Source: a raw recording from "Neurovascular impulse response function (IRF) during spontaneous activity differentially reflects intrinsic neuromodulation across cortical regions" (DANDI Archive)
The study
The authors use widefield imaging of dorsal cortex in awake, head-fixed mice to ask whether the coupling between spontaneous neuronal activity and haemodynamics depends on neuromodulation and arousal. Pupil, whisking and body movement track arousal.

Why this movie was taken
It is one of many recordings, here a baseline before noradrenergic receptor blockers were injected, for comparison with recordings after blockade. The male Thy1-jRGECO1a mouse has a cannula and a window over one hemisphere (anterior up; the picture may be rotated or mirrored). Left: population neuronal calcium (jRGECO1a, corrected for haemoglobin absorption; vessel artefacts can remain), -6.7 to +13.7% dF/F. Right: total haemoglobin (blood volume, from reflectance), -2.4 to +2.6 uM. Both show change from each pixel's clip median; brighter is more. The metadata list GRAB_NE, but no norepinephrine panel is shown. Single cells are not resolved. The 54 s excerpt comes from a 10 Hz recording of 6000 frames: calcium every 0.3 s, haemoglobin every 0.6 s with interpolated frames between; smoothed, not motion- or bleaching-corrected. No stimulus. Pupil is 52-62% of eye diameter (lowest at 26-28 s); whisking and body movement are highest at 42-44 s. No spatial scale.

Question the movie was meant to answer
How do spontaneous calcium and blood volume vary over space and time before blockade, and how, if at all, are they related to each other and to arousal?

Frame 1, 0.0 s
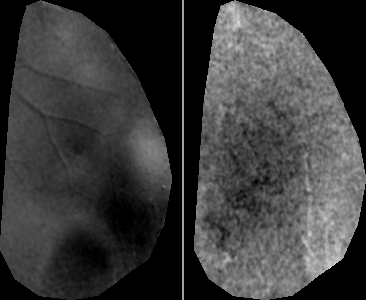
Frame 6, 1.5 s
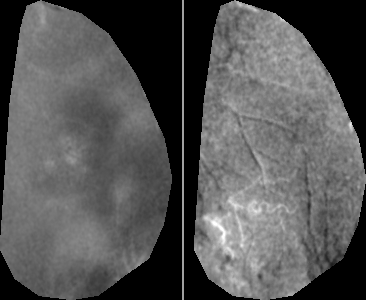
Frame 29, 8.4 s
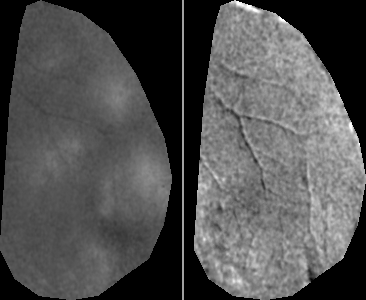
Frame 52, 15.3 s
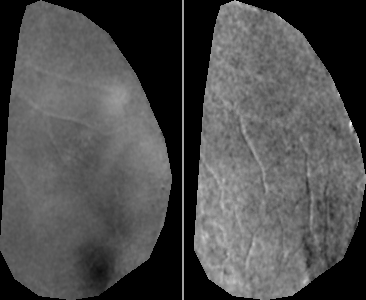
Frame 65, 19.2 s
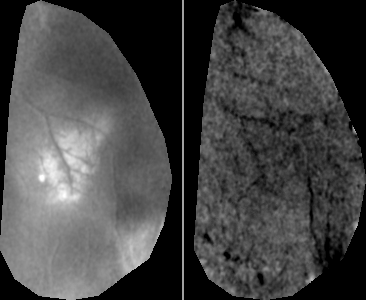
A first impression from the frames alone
The centre of the most excitable patch becomes a focal calcium low between bursts. Seen: at 0.0, 7.5, 27.6, 38.4, 46.2, 52.2 and 54.0 s a compact spot, smaller than the patch, lies below the surrounding cortex at the same place, inside the area that fires hardest at 13.8, 36.9 and 43.2 s. The notes describe broad central lulls but not this fixed focal minimum. Inference: the most strongly recruited column may also go most silent, through adaptation, local inhibition or a local down-state. Alternatives: the site has larger fluctuations around its own median, or a penetrating vessel leaves a haemoglobin correction residue. The medial patch shows no equally obvious spot.

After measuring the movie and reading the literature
Dark calcium spot depends on the chosen baseline
One small spot of mouse cortex looks darkest between bursts of activity in one 54-second clip, but the contrast vanishes when each point is measured from its own usual low level instead of its median, and there is no sign that the spot falls silent because it has just fired hard.

What could not be tested comes first. The clip holds 54 s of a ten-minute recording, without raw reflectance, electrical or single-cell data, so no test here shows whether neurons at the spot are silent or inhibited.

The observation is sound. A compact patch of cortex between the limbs of a forked vessel is darker than its surround in 7 of 7 named frames, by 1.4% dF/F on average, lower than at any of 1552 control positions. Its shape reproduces between alternate quiet frames (r=0.96). It does not lie on a vessel, and haemoglobin accounts for 22% of the difference.

The proposed meaning, that the most strongly recruited column goes most silent, is not supported. Two neighbouring sites stand out more in large bursts and show no dip. Depth was nominally related to the preceding burst over 22 minima (p=0.03), but not after removing the ring slope and using circular shifts (rho=-0.11, p=0.64).

The reference explains the picture better. Each pixel is shown relative to its median over this excerpt, and that step could itself make the spot. When each pixel is measured from its own usual low level, taken from the other half of the clip, the contrast goes from -1.10 to -0.14% in one direction and from -0.99 to +0.41% in the other. The spot's median stands 6.25% above its floor, against 4.76% for the ring. In the other baseline run these are 3.45 and 3.05%, and the dark spot is almost gone there although the site's burst excess remains. It is also absent under blockade, so it repeats in 0 of 2 other runs of this mouse.

Several measurements resist the simplest version, in which the spot just swings proportionally more. Seven of seven lows fall below a line fitted to all other frames, and six of seven below a small-signal fit. Scaling by standard deviation leaves a residue (p=0.013), and that is the most sensitive scaling test; the 80th-percentile version, which finds nothing, missed 62 of 170 injected 1.4% dips. Subtracting the 10th percentile of other frames left -0.62%. A constant undershoot present in both halves would also pass as floor. I therefore hold the reference explanation at about 65%, not higher. That frequent small activity lifts the median is inference.

The record does not mention such a spot, and the source paper was not found. The nearest paper opened, PMC8032960, already shows that baseline choice changes interpretation. What remains new is one local example, from one mouse and one clip.

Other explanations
1. Active silencing (adaptation, inhibition, down-state) (about 15%). For: the lows exceed linear scaling in 6-7 of 7 frames and on SD scaling; on 22 minima depth and prior burst gave rho=-0.45, p=0.03 (and -0.44, p=0.04 after a gain correction). Against: with ring slope removed and circular shifts, rho=-0.11, p=0.64, 52 frames; the lows do not exceed the floor of the other half; 2 of 2 sites with greater large-burst contrast show no dip; 0 of 2 other runs repeat it. In the one late 2.4 s lull the difference goes from -1.1 to about -1.8% without rebound, which fits neither rival uniquely. 54 s has little power, and no interneuron or electrical data exist here.
2. Fixed optical or expression gain alone (about 10%). For: equal ratios within the clip. Against: not carried to similar lows in the other baseline run; linear fits leave residuals.
3. Haemoglobin-correction residue (about 7%). For: 22% of variance. Against: not on a vessel, most survives regression. Raw reflectance is unavailable, so the first reader's vessel test could not be run fully.
4. Noise, clipping or drift (about 3%). Against: r=0.96, 0.2% clipping, present in 3 of 3 thirds (-0.86, -0.78, -1.05).

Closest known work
Nearest: PMC8032960, opened in passages. Same: the choice of F0 changes how calcium signals are interpreted, including negative mean amplitudes. Different: rats and cocaine; no cortical spot and no clip-median reference. What is left as new is only this one local example.

PMC5604087, opened in passages: large brief cortical events in some GCaMP6 lines. Same: strong brief bursts. Different: indicator and lines; the passages do not describe a focal low between events.

PMC6181368, opened in passages: Thy1-jRGECO1a lines, expression differing by area. No focal low in the passages.

PMC11177117, opened in passages: widefield Thy1-jRGECO1a imaging with haemoglobin correction. No focal low in the passages.

PMC5444901, not opened, abstract only: interneurons control up and down states; related to the proposed mechanism.

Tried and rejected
- Haemoglobin or vessel cause: not the main one.
- Burst-dependent adaptation: nominal p=0.03 did not survive ring-slope removal and circular shifts.
- Fixed gain as sole cause: fails across runs and leaves residuals.
- My earlier wording, 'larger two-sided swings', and 80% confidence: narrowed to a reference effect at 65% after the residuals and SD result. My earlier claim that injected dips were clearly recovered at every control site was too strong; detection is now counted.
- Noise, clipping, drift.
- Automatic patch choice in the blockade run landed elsewhere, so the registered site was measured instead.
- One script failed and was repeated.
- A conspicuous ring around the area in the blockade run is a separate matter, not pursued.

